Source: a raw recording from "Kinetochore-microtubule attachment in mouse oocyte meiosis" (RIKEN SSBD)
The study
The authors ask how the stability of attachments between kinetochores and spindle microtubules is regulated in space and time during meiosis I, including the part played by the kinases Aurora B and C.

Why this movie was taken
It is one of several similar recordings, apparently made to follow Aurora B/C activity at chromosomes and its response to an inhibitor. One oocyte expresses an H2B-tagged FRET sensor of Aurora B/C activity. The archive says 500 nM AZD1152, an Aurora kinase inhibitor, was added 1.5 h after nuclear envelope breakdown. The frame of addition and the stage at the first frame are not recorded, and this may be an untreated control. Left: fluorescence, maximum projection of 5 confocal planes 5 µm apart; green is donor, magenta acceptor, scaled separately, so hue is not a calibrated ratio. Right: transmitted light, middle plane. 47 frames, about 5.03 min apart, 0 to 231.2 min; field 30 µm, 0.119 µm per pixel. Smoothed, bleaching uncorrected; whole-field jumps are probably re-centring.

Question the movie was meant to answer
Does the balance of the two sensor channels on the chromosomes change over time, with or without inhibitor, and if so when?

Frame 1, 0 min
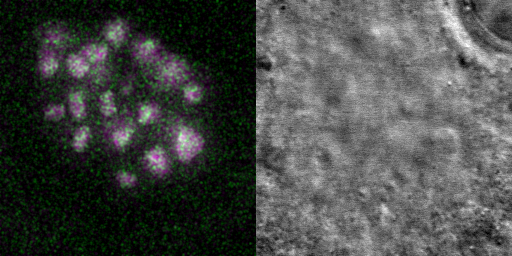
The oocyte is in early meiosis I, most likely prometaphase: its chromosomes are condensed and individually resolved but not yet gathered into a plate. The H2B-tethered sensor marks at least fifteen compact chromatin bodies spread over roughly 20 µm. A mouse oocyte has twenty bivalents, each a pair of homologues held together by crossovers, so the larger masses are probably neighbours overlapping in projection. Transmitted light shows granular cytoplasm with no clear nuclear boundary or nucleolus, consistent with nuclear envelope breakdown having occurred. The spindle is unlabelled, so its shape is unknown.

In mouse oocytes, microtubules normally assemble around the chromosomes, become bipolar over hours and bring the bivalents to the equator. Aurora B/C phosphorylate kinetochore proteins and destabilise microtubule attachments, allowing errors to be corrected, while phosphatases oppose them. The sensor reports this balance across chromatin, not only at kinetochores. In the widely used Aurora B design, phosphorylation lowers FRET, so inhibition by AZD1152 should raise acceptor relative to donor.

Both channels now mark every clear bivalent, giving a starting balance but no absolute kinase activity. The fine mottling within chromosomes is largely noise and cannot be read as local differences in phosphorylation.

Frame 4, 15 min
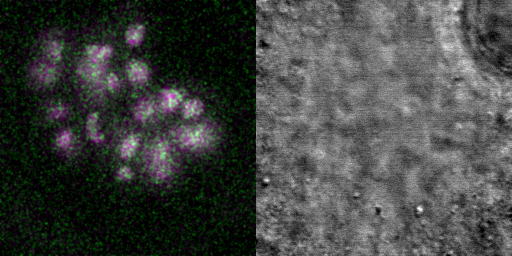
The bivalents are still being moved individually, with no plate forming, which fits continuing prometaphase. Over 15 minutes several shift by roughly 2 to 3 µm relative to their neighbours. The group along one upper flank moves inward, while a bivalent on the opposite lower edge moves slightly outward and another nearby barely moves. Such unequal paths cannot come from whole-cell drift alone. The cloud still spans about 20 µm, so this is rearrangement rather than net gathering.

Probably microtubules and chromosome-bound motors are pushing and pulling on chromosome arms and kinetochores while many attachments are still temporary; the unlabelled spindle leaves this a guess. One bivalent shows a longer, curved profile by 15 min, which could be stretching or simply turning into side view. Others blur or sharpen as they cross the widely spaced planes.

Donor and acceptor persist on the clear bivalents without a consistent shift, so there is no visible sign yet of an Aurora B/C response.

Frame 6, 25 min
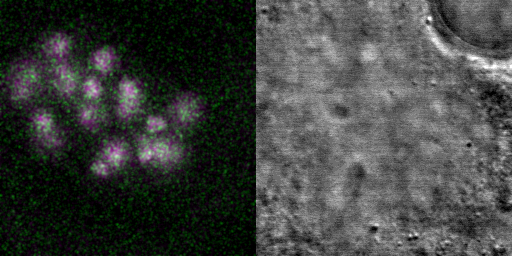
The bivalents are still in prometaphase. They keep changing neighbours, but the cloud still spans roughly 20 µm with no plate forming. At 20 min several bivalents on one flank encircle a chromatin-free gap a few micrometres wide, and by 25 min that outline has broken up. In other mouse oocyte studies, bivalents collect in a belt around the early spindle. A young microtubule mass could occupy the gap, but one short-lived arrangement in projection is weak evidence.

The curved bivalent keeps its shape to 20 min, so its profile was not momentary blur, though stretching and side view remain indistinguishable. It cannot be followed to 25 min. Fewer, broader bodies are resolved then, probably because bivalents overlap or lie between sampled planes; this is not chromosome loss or decondensation. The cytoplasm and large round body also shift, so only relative chromosome movements are informative.

Both sensor channels persist without a consistent shift, giving no visible evidence of altered Aurora B/C activity.

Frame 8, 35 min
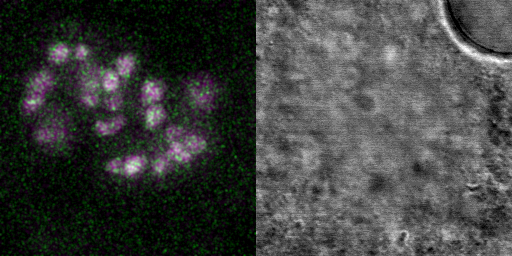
The bivalents remain in prometaphase, still shuffling without congressing: the cloud keeps a span of about 23 µm and no plate forms. The sharper view at 35 min again resolves at least fifteen bodies, supporting the earlier reading that overlap and focus, not chromosome loss, reduced the count at 25 min. An elongated mass near the middle shows two lobes at 30 min and two bodies about 3 µm apart at 35 min. These are more likely neighbouring bivalents than homologues separating, which would be premature here.

Along one edge, two clusters become a more continuous arc, leaving a chromatin-poor strip between them and the inner group. Microtubules could be pushing chromosomes toward the surface of a young spindle, but this is a guess from one projected frame. A bivalent at the far flank sharpens and blurs again, probably by moving in depth.

The channel balance flickers between frames but shows no sustained shift, so there is still no visible Aurora B/C response.

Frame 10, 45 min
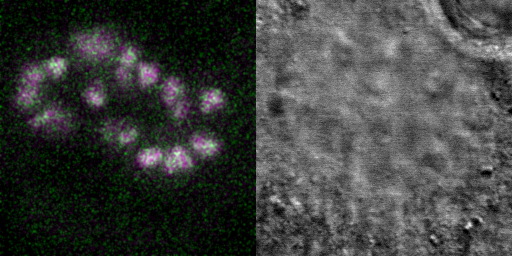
The bivalents are reorganising from a scattered cloud into a ring, still in prometaphase and without a metaphase plate. By 40 min several members of the inner group lie in an arc along the upper flank. By 45 min bivalents outline an elongated oval of roughly 24 by 17 µm, with a chromatin-poor interior several micrometres across and only a couple of bodies lying inward of its rim. This gap is larger than the one at 20 min and builds over two frames. Because the projection combines five depths, an empty middle argues for a belt rather than a closed shell, though the planes are widely spaced.

In other mouse oocyte studies, chromosomes are pushed to the surface of the growing microtubule mass and form such a prometaphase belt before biorientation. That probably explains this ring, with chromosome arms carried outward by motors, but the spindle remains unseen.

Donor and acceptor still mark the clear bivalents without a sustained shift, so this rearrangement shows no accompanying visible Aurora B/C change.

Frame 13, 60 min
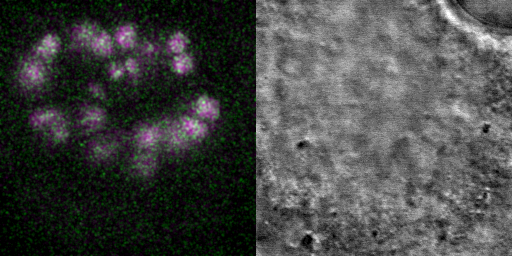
The bivalents hold their ring through this interval, still in prometaphase without forming a plate. The chromatin-poor middle persists in every frame and the outline stays near 24 by 18 µm, so the arrangement outlasts the short-lived gap at 20 min and strengthens the case for a prometaphase belt. The ring is not static: its slanted oval becomes rounder as several upper-flank bivalents shift outward, while neighbours on the opposite flank largely stay in a row that blurs and tilts. Two bodies on the upper flank, merged at 55 min, resolve about 2 µm apart by 60 min, more likely adjacent bivalents than separating homologues.

A few smaller, dimmer bodies still lie inside the rim, so the belt is incomplete, or some bivalents sit above or below the probable microtubule mass. Sliding around such a mass without biorientation would explain movement at constant span, but this is inferred.

The sensor now leans slightly toward acceptor: at 50 to 60 min the balance on clear bivalents averages about 6% above its first 35 min, more than the usual 2-3% frame-to-frame scatter. In this sensor design that is the direction of lower Aurora B/C phosphorylation, but donor bleaching or a depth change could do the same, so the cause is open.

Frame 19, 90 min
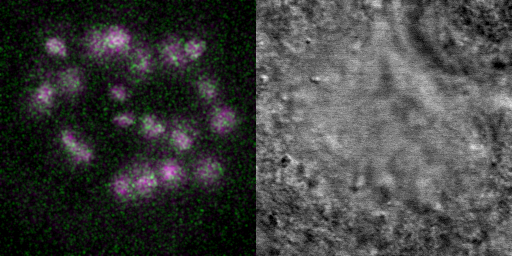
The bivalents are still in prometaphase, but the ring reorganises rather than collapsing to a plate. The joined row along one flank holds until 75 min, steepening as it goes, then by 80 min has separated into distinct bodies. Two bivalents lie well inside the rim at 80 min, and by 90 min about four smaller bodies cross the once-empty middle. About nineteen bodies now resolve over roughly 24 by 20 µm, close to the expected twenty bivalents. This weakens my reading of a stable belt: the belt may be tilting, or bivalents may be sliding over or into a probable microtubule mass. Smoother, granule-poor cytoplasm around the chromosomes fits a spindle region excluding organelles, though focus contributes.

One bivalent on the far flank is crescent-shaped from 65 to 75 min, and a rod about 5 µm long lies near there by 90 min. If it is the same one, it could be stretching, turning or overlapping a neighbour.

The sensor keeps its small acceptor lean, about 6% above the first 35 min, without a further step. Donor has fallen more than acceptor since the start, which fits either lower Aurora B/C phosphorylation or donor bleaching.

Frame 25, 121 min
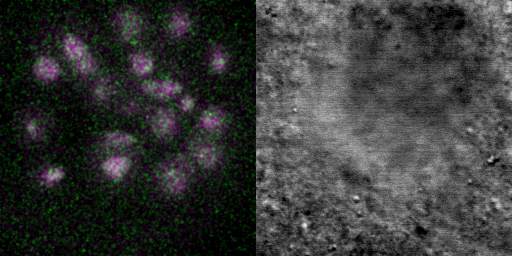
The bivalents are still in prometaphase: they disperse through the former ring's interior instead of gathering at an equator. The tight row along the lower flank separates by 101 min, while several bodies form a diagonal chain across the middle. At 121 min about seventeen bodies still span roughly 24 by 21 µm. This no longer supports a stable belt. Bivalents are probably sliding over or through the microtubule mass, although a tilted belt could also look filled in. The granule-poor zone persists, consistent with a spindle region.

The long rod shows two lobes at 95 min, then blurs and appears as a single compact body by 106 min, favouring turning or overlapping bivalents over lasting stretch.

The whole group drifts and is partly clipped by 111 min. Only about eight bodies remain visible at 116 min, but most return by 121 min, so a depth or position shift explains the gap, not chromosome loss.

The sensor balance stays on a plateau, about 7% further toward acceptor than at the start, with no abrupt step in this interval that would mark the arrival of an inhibitor.

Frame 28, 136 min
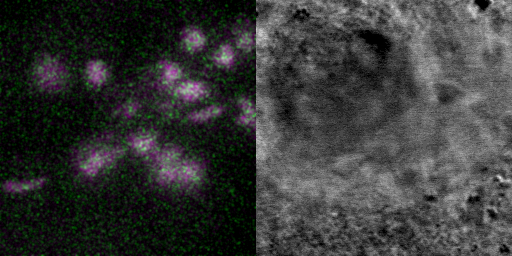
The bivalents remain in prometaphase and are spreading rather than congressing. At 136 min about fourteen bodies reach at least 29 µm across, against roughly 24 µm at 121 min, and some are cut off at the field edge. Only about seven were visible at 126 min and many more returned at 131 min, so a depth shift again hides bivalents, and part of the widening may be a new view.

One outlying bivalent, a hazy body at 131 min, is a slim rod about 5 µm long by 136 min, and a second rod lies across the cloud. Microtubule pulling could stretch them, but bivalents lying side-on would look the same. Four bodies on the lower flank have partly merged in projection.

A sharply outlined round body about 15 µm wide comes into focus at 126 min, perhaps a vacuole or an injected oil droplet. Its defocused shadow may explain much of the dark, smooth zone, which weakens my spindle-region reading.

The sensor keeps its slight acceptor lean; the wider scatter here follows the loss of bivalents from view.

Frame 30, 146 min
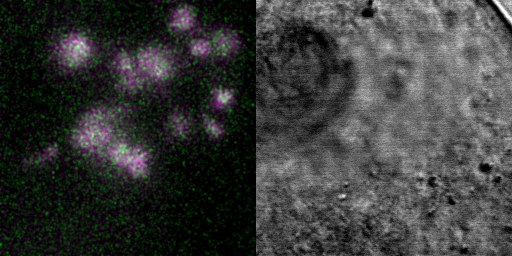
The bivalents remain in prometaphase, drawing into a tighter group without forming a plate. By 146 min the cloud is about 25 by 20 µm and wholly in view, so the spread I described at 136 min was not sustained. Two outlying bivalents close from about 5 to 3 µm apart by 141 min, then appear as one hazy body, either meeting or overlapping in depth. The outlying rod moves closer to the lower flank and keeps its slim, roughly 5 µm profile for three frames, so it is not momentary blur, though stretch and side view remain possible. Microtubule pulling probably contributes.

What is probably the oocyte's edge enters view, with the nearest bivalent about 4 µm away in projection; re-centring means this does not show migration. Smooth cytoplasm now extends beyond the round body beneath many bivalents, partly restoring the spindle-region reading.

Donor and acceptor vary between bodies, and their average still leans slightly toward acceptor compared with the start; nothing new happens to it in this interval.

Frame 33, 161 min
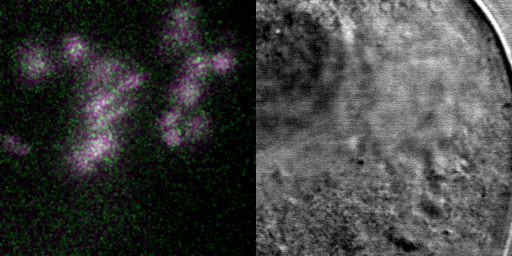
The bivalents are regrouping into two uneven columns, still in probable prometaphase. Separate clusters on one side merge by 156 min into a column about 13 µm long, while bodies opposite line up as a looser chain by 161 min. A chromatin-poor corridor lies between them, with column centres about 10 µm apart. This is unlikely to be anaphase: no plate came first, the gap was already open at 146 min, and several bivalents lie outside both columns. A tilted belt around the probable spindle could look like this.

Within the denser column, slim profiles run roughly parallel at 156 and 161 min. Spindle microtubules may be starting to orient bivalents together, but overlap prevents identifying individuals. The outlying rod becomes compact at 156 min, then a short rod with the opposite tilt, favouring turning over sustained stretch. Its outward displacement largely follows whole-cell drift.

The sensor's acceptor lean is still present, at about 5% averaged over the interval, and may be starting to ease.

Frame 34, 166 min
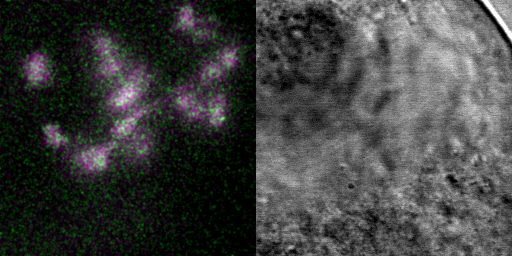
The bivalents remain in prometaphase, and the two-column arrangement is breaking up rather than resolving into a plate or separated sets. The looser chain bends into a V whose tip points toward the denser column, narrowing the chromatin-poor corridor there to roughly 4 µm. The denser column loosens into several bodies along about 15 µm. This weakens the anaphase alternative further and suggests the corridor was a passing arrangement, perhaps one view of a tilted belt.

Two neighbouring slim profiles in the column remain roughly parallel, supporting a shared local orientation, probably along microtubules, although overlap could mimic it. The probable outlying rod now lies about 5 µm from the column's lower end, closer than before, so it may be returning to the group. The whole oocyte also shifts, so only these relative changes count.

A slanted dark streak in the smooth cytoplasm nearly coincides with one bright bivalent, consistent with chromosomes lying within that granule-poor zone. The sensor's slight acceptor lean persists, with no step in this frame.

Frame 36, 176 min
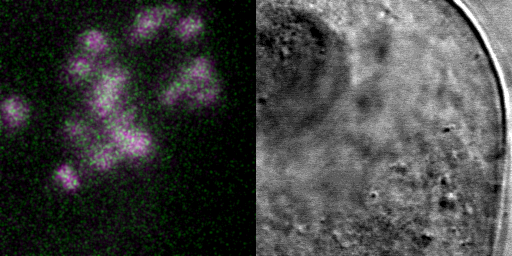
The bivalents are still in prometaphase, exchanging neighbours between clusters without forming a plate. At 171 min, several bodies nearly bridge the lower end of the corridor and link the two clusters in projection. By 176 min, the bridge is gone and a gap of about 3 µm has reopened. Such reversible joining argues further against anaphase and fits bivalents sliding on a probable spindle, though a tilting belt or depth changes could mimic it. The smaller cluster tightens from a V into a hazy wedge about 7 by 5 µm, where individuals overlap.

One outlying bivalent stays roughly 10 to 11 µm from the centre of the denser column despite whole-oocyte drift. It may lack attachments that draw it inward, but the unseen spindle leaves this a guess. Near the column's lower end, a blurred body sharpens, probably by moving in depth; the former rod can no longer be identified securely, so its suggested return is unconfirmed.

The sensor's acceptor lean has eased, to about 2% above the starting balance.

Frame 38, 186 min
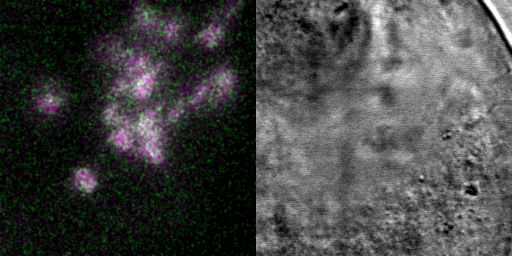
The bivalents remain in prometaphase, but one cluster is being drawn out into a line instead of joining a plate. The hazy wedge narrows by 181 min and becomes a slim, beaded chain about 9 µm long at 186 min, its inner end reaching to within 1-2 µm of the denser column. Because the chain is beaded, it is more likely several bivalents in a row than one stretched bivalent. A faint strand beside an upper-flank bivalent runs roughly parallel to it at 186 min. Both may follow microtubules, though turning into side view could mimic this, and the strand appears in only one frame.

The column's lower mass, merged at 181 min, opens into at least three bodies, arguing against lasting aggregation. The far outlier still lies about 11-12 µm from the column's centre despite whole-oocyte drift. The lower outlier moves away, from about 2 to nearly 4 µm beyond the nearest edge of the column, so neither is visibly congressing.

The sensor balance shows no step and stays only slightly toward acceptor.

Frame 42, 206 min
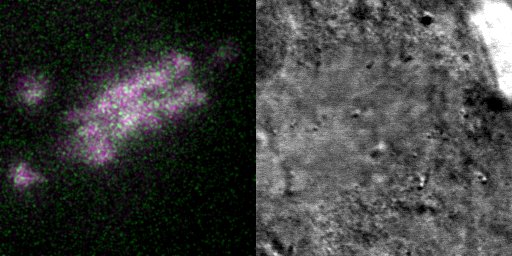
Most bivalents are now drawing into one compact band, the strongest gathering so far, although alignment is incomplete. The column's clusters merge progressively from 191 to 196 min, and by 206 min a dense band about 18 µm long and 7-8 µm wide replaces most of the scattered group. Nearby chain bivalents have probably joined it, so the 186 min contrast between forming a chain and joining a plate now looks premature.

Whether the band is a metaphase plate is uncertain. Until 201 min it runs roughly along the nearby cell margin, as a plate would on a spindle with one pole at the cortex. By 206 min it has swung by several tens of degrees and its far end points at the margin, which would suit bivalents strung along a spindle better than lined up across it. A spindle lying parallel to the margin or a tilted belt seen edge-on is also possible; field and focus change in the same frame.

Two parallel strips about 4 µm apart could be rows of bivalents or the two sides of stretched bivalents; early anaphase is less likely without a preceding stable plate. Two outliers lie near the band's inner end, and a faint body beyond its outer end. The sensor balance has returned close to its starting value, without a step as the band forms.

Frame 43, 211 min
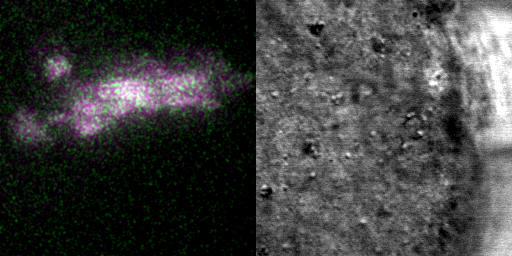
Most bivalents stay gathered in the band, which is being drawn out toward the cortex rather than settling into a plate. Its dense core lengthens from about 18 to 20 µm and narrows to roughly 6 µm. It turns by another 20° or so and now lies almost at right angles to the cell margin. A plate on a spindle with a pole at the cortex should lie parallel to the margin, so bivalents are probably strung along the spindle, or the spindle lies parallel to the surface. The two parallel strips seen at 206 min no longer resolve, which fits overlapping rows of bivalents or a changed view better than homologues moving apart.

The far end of the chromatin, now continuous with the former faint body, reaches the margin beside a pale zone outside the granular cytoplasm. This could be the start of a cortical protrusion or only the space beyond the membrane.

The two outliers near the inner end draw closer to each other, from about 10 to 8 µm apart, and the lower one is joined to the band by a faint strand. New microtubule attachments could be pulling them in, but one frame cannot separate this from turning or the change of depth shown by the altered cytoplasm.

The sensor balance does not shift.

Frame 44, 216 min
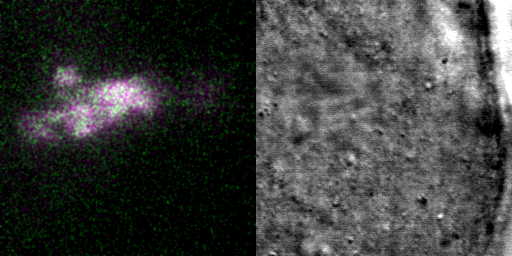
The two stragglers appear to be joining the inner end of the band, although the whole array is also turning or shifting in depth. The lower outlier, linked by only a faint strand at 211 min, now merges with the near end of the band in projection. The upper one lies about 2-3 µm from the band's edge, down from roughly 4-5 µm, and the two outliers are about 7 µm apart. Approach over successive frames makes microtubule-driven movement more plausible, but rotation could shorten these distances too.

The cortical half of the band fades to a dim haze beyond a short gap. Most of this fading is chromatin leaving the sampled planes: total chromosomal signal falls by nearly a third in one frame, which segregation alone would not cause, and the oocyte edge and cytoplasmic granules change at the same time. The haze holds only a few per cent of the visible signal, so this frame cannot show whether chromatin has also begun to divide there. The array's apparent shortening therefore does not demonstrate tighter alignment.

The band still points at the cell margin, an unusual direction for a plate about to divide toward the cortex. Donor and acceptor dim together where it fades, with no evident Aurora B/C response.

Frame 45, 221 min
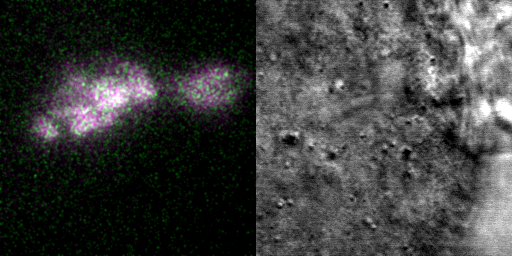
The oocyte is probably beginning to form its first polar body, with part of the chromatin carried into the cortex. The haze beyond the band at 216 min is now a distinct mass, about 8 by 5 µm, separated from the larger one by a dip about 2 µm wide that still holds signal. Total chromosomal signal has recovered, so the 216 min fading was mostly depth; what is new is the constriction and the altered cortex. The smooth cell margin gives way to a bulging, granular region with dark creases, as expected if the cortex is protruding and starting to constrict.

The chromatin divides along the band's own long axis, with the masses about 13 µm apart centre to centre. Homologues leaving a metaphase plate would move at right angles to it, so either the band was not a plate or a mass strung along the spindle is being pinched across. The smaller mass has roughly a fifth of the projected signal, pointing to uneven division, though depth may exaggerate this.

The upper outlier blends into the larger mass, but the lower one is again a separate body, so its joining was not secure. In other mouse oocytes, loss of Aurora B/C activity causes misalignment, premature segregation and failed cytokinesis (PMC4534787); treatment here is unconfirmed. The two masses show similar channel balance.

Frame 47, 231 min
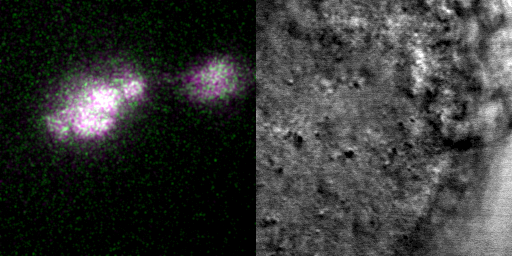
The oocyte is continuing to form a polar body, and the two chromatin masses move apart. The gap widens steadily, from about 2.5 to 4 to 5 µm, while their centres separate only from about 13 to 14.5 µm, so roughly half of the widening comes from each mass compacting. The larger mass shortens from about 15 to 12-13 µm and the smaller rounds up to about 6 µm. The smaller lies within the granular bulge at the cortex, whose base keeps a dark crease. This fits anaphase I spindle elongation and an actomyosin ring starting to pinch, though neither spindle nor actin is labelled and abscission is not seen.

A narrow strand crosses the gap at 231 min, several times brighter than the space beside it in the middle of the gap. It is more likely lagging or bridging chromatin than blur. The lower outlier merges with the larger mass, so that chromatin probably stays in the oocyte, although overlap is possible. The smaller mass keeps only about a fifth of the projected signal in all three frames, which favours uneven segregation, but widely spaced planes could still undercount it.

Aurora B/C normally leave chromosomes for the midzone at anaphase. The average balance is back at its starting level, and the masses differ too inconsistently, with the brightest chromatin near saturation, to report a timed Aurora B/C response.

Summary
In meiosis I, a spindle must capture and align bivalents (paired homologues) before separating them. Aurora B/C normally destabilise kinetochore attachments, allowing errors to be corrected, while phosphatases oppose them. Here the H2B-tethered sensor marks the chromosomes; the spindle is unseen.

Bivalents begin scattered over about 20 µm in prometaphase. They form a ring with a chromatin-poor middle by 45-60 min, resembling the prometaphase belt known from other mouse oocytes, then refill its interior from 80 to 121 min. From 146 to 186 min, clusters repeatedly join, part and form chains, probably as microtubules move bivalents without lasting alignment.

Most gather into a band at 191-206 min, with stragglers outside it. The band turns until it points at the cell margin, so a true metaphase plate is doubtful. At 216 min its outer part mostly leaves the sampled planes. From 221 min the chromatin divides along the band's own axis, and by 231 min a smaller mass lies in a granular cortical bulge about 5 µm from the rest, still joined by a faint strand. This fits anaphase I and early polar body formation with disordered segregation. Abscission is not seen.

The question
The balance does change, but slowly and slightly. On brightness-matched chromatin, acceptor relative to donor averages about 6% above its 0-35 min level by 50-60 min and stays 6-8% above to about 146 min. It eases through 151-201 min and is back at, or just below, its starting level by 206-231 min. Frame-to-frame scatter is usually about 2-3%. No abrupt step marks drug addition.

The direction of the rise is that expected for lower Aurora B/C phosphorylation, but the cause is not established. All three sibling recordings also rise slowly; two of them, which like this one later gather chromatin into compact masses, fall back, while the third does neither. Bleaching, depth, display scaling and chromatin geometry could contribute, although the return argues against donor bleaching alone. The drug, if used, may precede the first frame, and no recording is labelled as a control. Background-corrected ratios from raw data, with known controls, are needed.

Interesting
1. The chromatin splits along the band's long axis rather than across a plate, after stragglers at 206-216 min. Anaphase may have begun without biorientation, as loss of Aurora B/C activity can cause (PMC4534787). Confidence is moderate for the geometry, low for the cause. Full-depth imaging of kinetochores, spindle and Mad2, with and without drug, would test this.

2. The ring persists for at least 15 min, then fills without forming a plate. Two of three siblings also begin as rings, supporting a prometaphase belt. The refilling is fairly secure; belt loss rather than tilting is not. Three-dimensional tracking with labelled microtubules would distinguish them.

3. The smaller mass holds about a fifth of the projected signal at 221-231 min, and a strand spans the gap. Uneven segregation with bridging chromatin is likely, though depth sampling limits confidence. One sibling raises a bulge but ends with a single chromatin mass, and another's linked masses draw back together. Aurora inhibitors cause cytokinesis failure in mouse oocytes (PMC3937256), so longer imaging should ask whether this polar body is retracted.

